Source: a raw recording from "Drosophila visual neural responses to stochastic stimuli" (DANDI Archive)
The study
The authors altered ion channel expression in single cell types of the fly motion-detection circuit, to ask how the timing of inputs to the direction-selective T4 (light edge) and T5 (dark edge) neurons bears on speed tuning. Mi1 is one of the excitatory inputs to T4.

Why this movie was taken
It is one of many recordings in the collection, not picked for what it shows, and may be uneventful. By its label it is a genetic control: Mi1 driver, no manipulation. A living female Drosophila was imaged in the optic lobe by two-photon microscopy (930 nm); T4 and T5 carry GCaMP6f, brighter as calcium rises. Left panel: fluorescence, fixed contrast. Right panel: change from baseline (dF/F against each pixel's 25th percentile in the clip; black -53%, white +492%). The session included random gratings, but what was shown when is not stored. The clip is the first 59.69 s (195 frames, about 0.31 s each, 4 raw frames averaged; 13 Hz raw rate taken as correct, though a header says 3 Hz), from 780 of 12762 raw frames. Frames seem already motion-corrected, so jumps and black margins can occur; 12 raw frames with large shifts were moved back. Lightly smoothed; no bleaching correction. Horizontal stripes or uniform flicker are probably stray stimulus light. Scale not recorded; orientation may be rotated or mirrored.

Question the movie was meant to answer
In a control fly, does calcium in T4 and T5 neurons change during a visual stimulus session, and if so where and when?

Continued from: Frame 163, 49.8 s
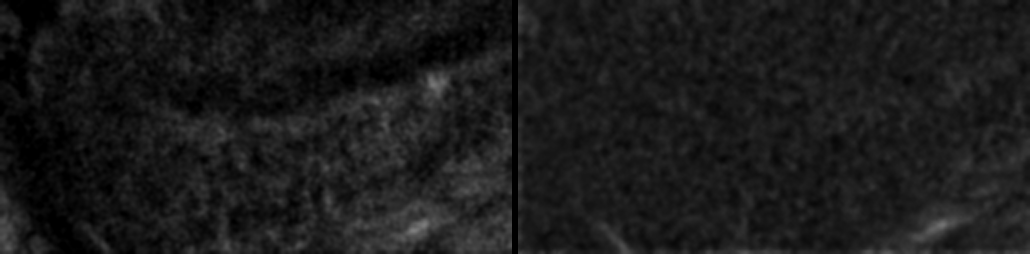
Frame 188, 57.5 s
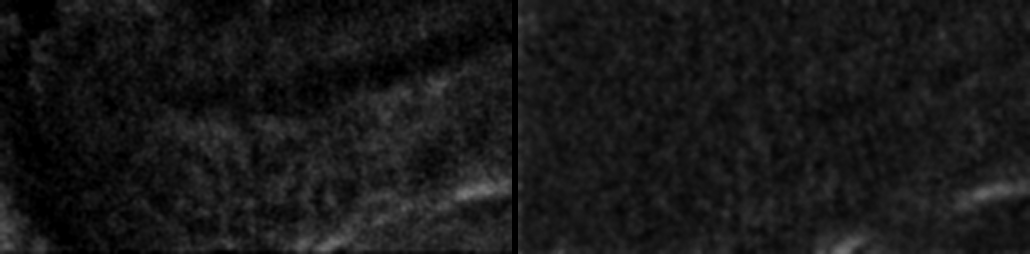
The T4/T5 terminals stay at rest on both sides of the dark gap, while calcium in the lower fibres falls and then rises again. Both fibres active at 49.8 s have lost most of their signal by 51.1 s and are at baseline by 52.3 s, without a new wave, so their activity does not reliably predict one. The faint speckle at 51.1 s is gone in the next view and is probably movement.

From about 55.4 s a smooth strand at the border where the third and fourth waves began brightens over about 1.5 s. By 57.5 s a second raised segment lies further along the lower edge, seemingly on the same fibre course. Stray light outside the tissue has stayed low and flat since about 51 s, so no edge seems to have been crossing when this began, and spontaneous activity of an axon bundle is possible. However, a resting bright spot beside the gap dims by 57.5 s, so a focus change may be bringing fibres into view.

More than 12 s have passed since the fourth wave began, so the waves are not strictly periodic, perhaps reflecting varied stimuli.

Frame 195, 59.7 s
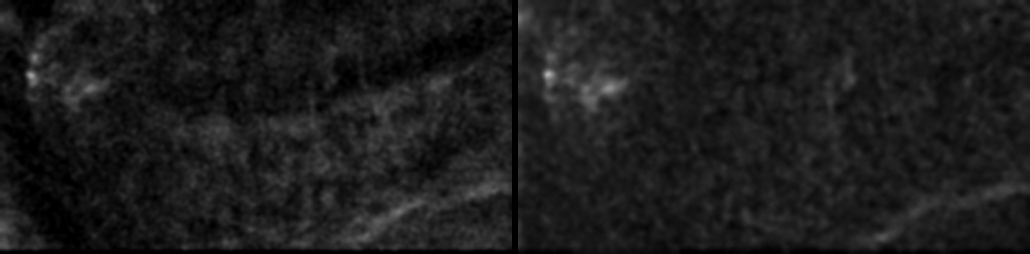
The T4/T5 terminals become active again, this time at the curved margin where the first two waves began and the last two ended. Outer marginal spots rise by 58.8 s, calcium spreads into a faint, diffuse arc by 59.1 s, and a compact cluster dominates at 59.4 s, about 170% above baseline. By 59.7 s the cluster is slightly dimmer but in place, and the outer spots are bright. Stray light outside the tissue has been rising since about 58 s, and most other flies in this collection also become active at this time. A new light stimulus is therefore probably driving these cells, and the order, margin first and then the band beside it, resembles the start of the first two waves. Whether a front follows is beyond the clip.

Faint upright processes rise in the lower neuropil at 58.5-59.1 s, and a patch bordering the dark gap nearer the other border rises at 59.1 s and fades after 59.4 s without advancing. The lower-edge segments give way to one continuous, weaker fibre, supporting a shared bundle, although a slight tissue shift may have brought it into focus.

Overall, this control fly shows repeated, local calcium rises in T4/T5: four travelling waves, two in each direction, separated by quiet. They are probably retinotopic responses to alternating light and dark edges.

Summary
T4 and T5 neurons compare inputs from neighbouring visual points and send direction-selective signals to retinotopic layers, probably the neuropil imaged here. Their GCaMP6f reports calcium driven by depolarization. The population rested until about 9 s, then local activity grew into a wave that recruited neighbouring neurites in turn and ended by 14.5 s. Further waves crossed at about 23–26.5, 32.6–35.4 and 44.9–48 s. Each took two to three seconds to cross, and most cells stayed above half-maximum for about 0.6 s.

The first two waves ran from the curved tissue margin to the opposite border; the last two ran back. Stray light outside the tissue rose around waves one and three, fell around two and four, and stayed flat between. Light edges, driving T4, and dark edges, driving T5 (PMC5582866), probably alternated, first one way and then the other. Marginal cells also fired at 43.1 s, and lower fibres at 55.4–57.5 s, while the light was flat.

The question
Yes. Calcium in labelled T4/T5 neurites clearly changes: quiet frames (2–7.7, 18.5–20.9, 30.5–31.7 and 41.8 s) contrast with four waves. Most activity lies on one side of the dark gap, with a fainter crossing about 0.3 s later on the other side in the fourth wave. Landmarks that stay in place while activity advances rule out drift as the main cause. Five other flies from the collection, two of them matched controls, show activity at nearly the same times, with the same order of directions, clearest in some and only a trend in others. That, with the stray light, ties the activity to a shared stimulus sequence. The stimulus itself is still inferred, and one control cannot show what Mi1 contributes. Absolute times depend on the assumed 13 Hz rate.

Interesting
1. Opposite directions use different terminals. The first two waves lie about twice as far from the gap as the last two, and activity maps overlap within a direction (r about 0.5) but not between directions (about −0.1 to 0). Two manipulated flies show the same separation; the two matched controls do not show it clearly. This fits opponent lobula plate layers (PMC7069908). I am fairly sure of the separation, unsure which layers. Edges in known directions with a layer marker would test this.

2. Light and dark edges probably gave waves one and two, and three and four, along the same paths. If so, T4 and T5 terminals share layers here. Confidence is moderate, since polarity rests on stray light. Another laboratory starts T4/T5 recordings with such edges (PMC13211874). The stimulus record would settle it.

3. Smooth lower fibres rise before the first wave and after the third and fourth. This mirror order is expected if they view a part of the scene that an edge meets early in one direction and late in the other. Confidence is low to moderate, given edge motion and the rise at 55.4 s without a light change. Sparse labelling with a calcium-insensitive red marker could trace them and correct for movement.

